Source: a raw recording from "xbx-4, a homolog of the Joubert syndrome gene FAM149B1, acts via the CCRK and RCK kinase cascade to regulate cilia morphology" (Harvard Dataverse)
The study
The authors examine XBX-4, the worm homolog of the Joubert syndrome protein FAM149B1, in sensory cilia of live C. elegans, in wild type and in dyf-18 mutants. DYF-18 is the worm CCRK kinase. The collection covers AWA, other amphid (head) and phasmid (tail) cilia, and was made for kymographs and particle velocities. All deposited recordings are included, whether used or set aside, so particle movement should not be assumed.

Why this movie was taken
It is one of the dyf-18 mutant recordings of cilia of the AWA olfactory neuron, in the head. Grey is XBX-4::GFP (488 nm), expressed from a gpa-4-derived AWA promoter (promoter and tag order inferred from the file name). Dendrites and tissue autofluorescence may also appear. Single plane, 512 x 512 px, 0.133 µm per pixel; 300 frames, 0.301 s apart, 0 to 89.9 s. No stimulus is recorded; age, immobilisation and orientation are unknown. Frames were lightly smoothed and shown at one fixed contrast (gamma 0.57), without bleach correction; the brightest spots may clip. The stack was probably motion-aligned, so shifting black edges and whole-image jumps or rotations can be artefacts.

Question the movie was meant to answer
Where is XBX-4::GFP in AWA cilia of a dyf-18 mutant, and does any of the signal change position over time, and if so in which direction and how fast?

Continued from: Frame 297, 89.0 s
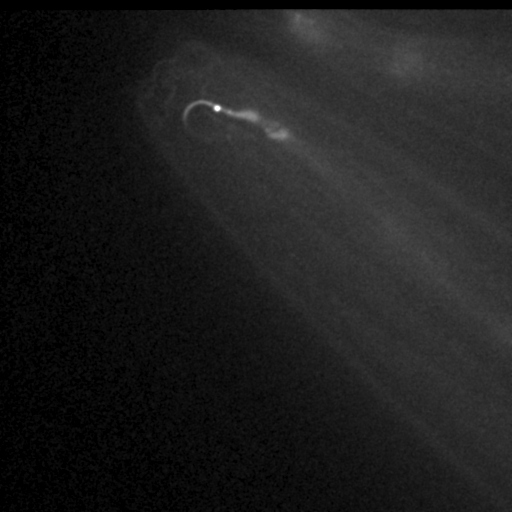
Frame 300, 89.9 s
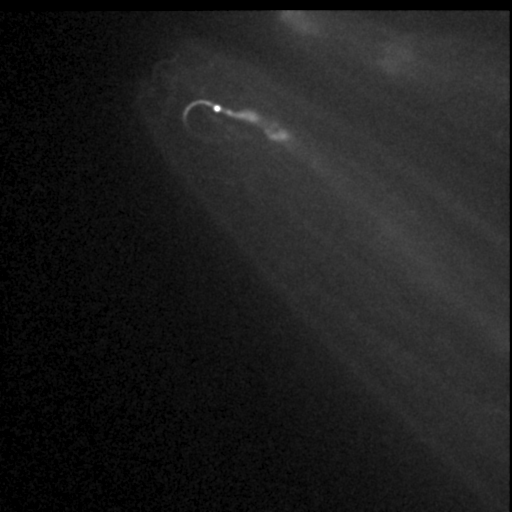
The mutant AWA ending closes the recording with its large XBX-4 stores still in place; 0.9 s is too short to follow a train, so this frame neither adds to nor weakens the tipward traffic seen along the loop. The cluster, swelling and bead hold their spacing to about 0.1 µm, and the small spot behind the bead stays put, again favouring a fixed deposit or local thickening.

The recurrent speck softens into a faint line, while some nose arcs fade and a thin line appears deeper in the head. With no spot passing between them, a slight tilt or focus change remains likelier than XBX-4 redistribution.

The second ending's haze shifts by roughly 1.5 µm relative to this cilium, a little over half of it in the last 0.3 s. The border visibly shifts by only about 0.3 µm, a lower limit because its earlier position was out of view, so this only modestly supports another animal.

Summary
The AWA neuron's dendrite supplies a sensory cilium at the nose, where IFT motors carry cargo along microtubules. Other work places DYF-18/CCRK upstream of DYF-5 in the control of ciliary length and AWA branching (PMC9391949). In this dyf-18 mutant, XBX-4::GFP forms a lumpy cluster, an elongated swelling and a compact bead about 9 µm from the cluster. Beyond the bead, a thin filament curls in a loop about 5 µm across.

From 0 to 89.9 s two populations coexisted. The large stores stayed in place, apart from shared head movements, including a turn of about 4° and back (73.7 and 77.6 s). From the bead, faint trains of XBX-4 left repeatedly (for example near 0.8, 24, 35, 47.5, 58, 72 and 79 s) and travelled tipward around the near side of the loop. The cluster, swelling, dendrite and returning limb dimmed, the first two by nearly two thirds, while the bead stayed bright. The cluster also blurred as the loop sharpened, so focal tilt and bleaching explain much of this, and stable position does not prove stable amount. The nose shifted roughly every 15 s, briefly defocusing limb and cluster.

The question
The movie answers both parts. XBX-4::GFP lies mainly in the cluster, swelling and bead, and more faintly in the dendrite, looped filament and an inner strand. The stores do not measurably move: cluster-to-bead spacing at 0.0 and 89.9 s agrees within about 0.1 µm. On the filament beyond the bead XBX-4 moves toward the tip, at about 0.2 to 0.4 µm/s over the first 2 µm (eight trains, median 0.3) and mostly 0.5 to 0.8 µm/s farther out, though two trains stayed near 0.25 to 0.3. A few fainter brightenings approach the bead from the swelling side at roughly 0.35 µm/s. No retrograde train was resolved, and none was seen in the dendrite, returning limb or inner strand, where the signal is weak. Two other dyf-18 recordings show the same outward, accelerating traffic, and one also shows occasional retrograde trains, so loss of DYF-18 does not abolish XBX-4 transport. Two wild-type recordings lacked a comparable looped filament and gave no usable tracks, so whether the mutation changes speed is untested.

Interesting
1. Trains start slowly beside the bead and usually speed up beyond about 2 µm (30.4 to 33, 62 to 66, 77 to 81 s). In other C. elegans cilia this marks passage through the transition zone and the change from kinesin-II to OSM-3 (PMC11043347). The bead could therefore sit near the ciliary base, with the swelling and cluster in the membrane behind it. Confidence in the acceleration is good, in its cause low. A transition-zone marker with tagged kinesins would test it.

2. The filament bends back in a stable loop, with an inner strand that may continue posteriorly beside the dendrite. This could be overgrowth, misguidance or abnormal branching. I am confident of the curve but unsure of its cause or connections. A membrane marker with tubulin in wild type, mutant and rescued worms, or electron tomography, would test it.

3. The bead, the spot 1.6 µm behind it and the returning-limb speck stay fixed while trains move nearby. They could be jammed cargo, membrane varicosities or strand crossings. Photobleaching the bead would show whether outgoing trains draw from it, and two-colour imaging with an IFT protein whether XBX-4 rides IFT trains.

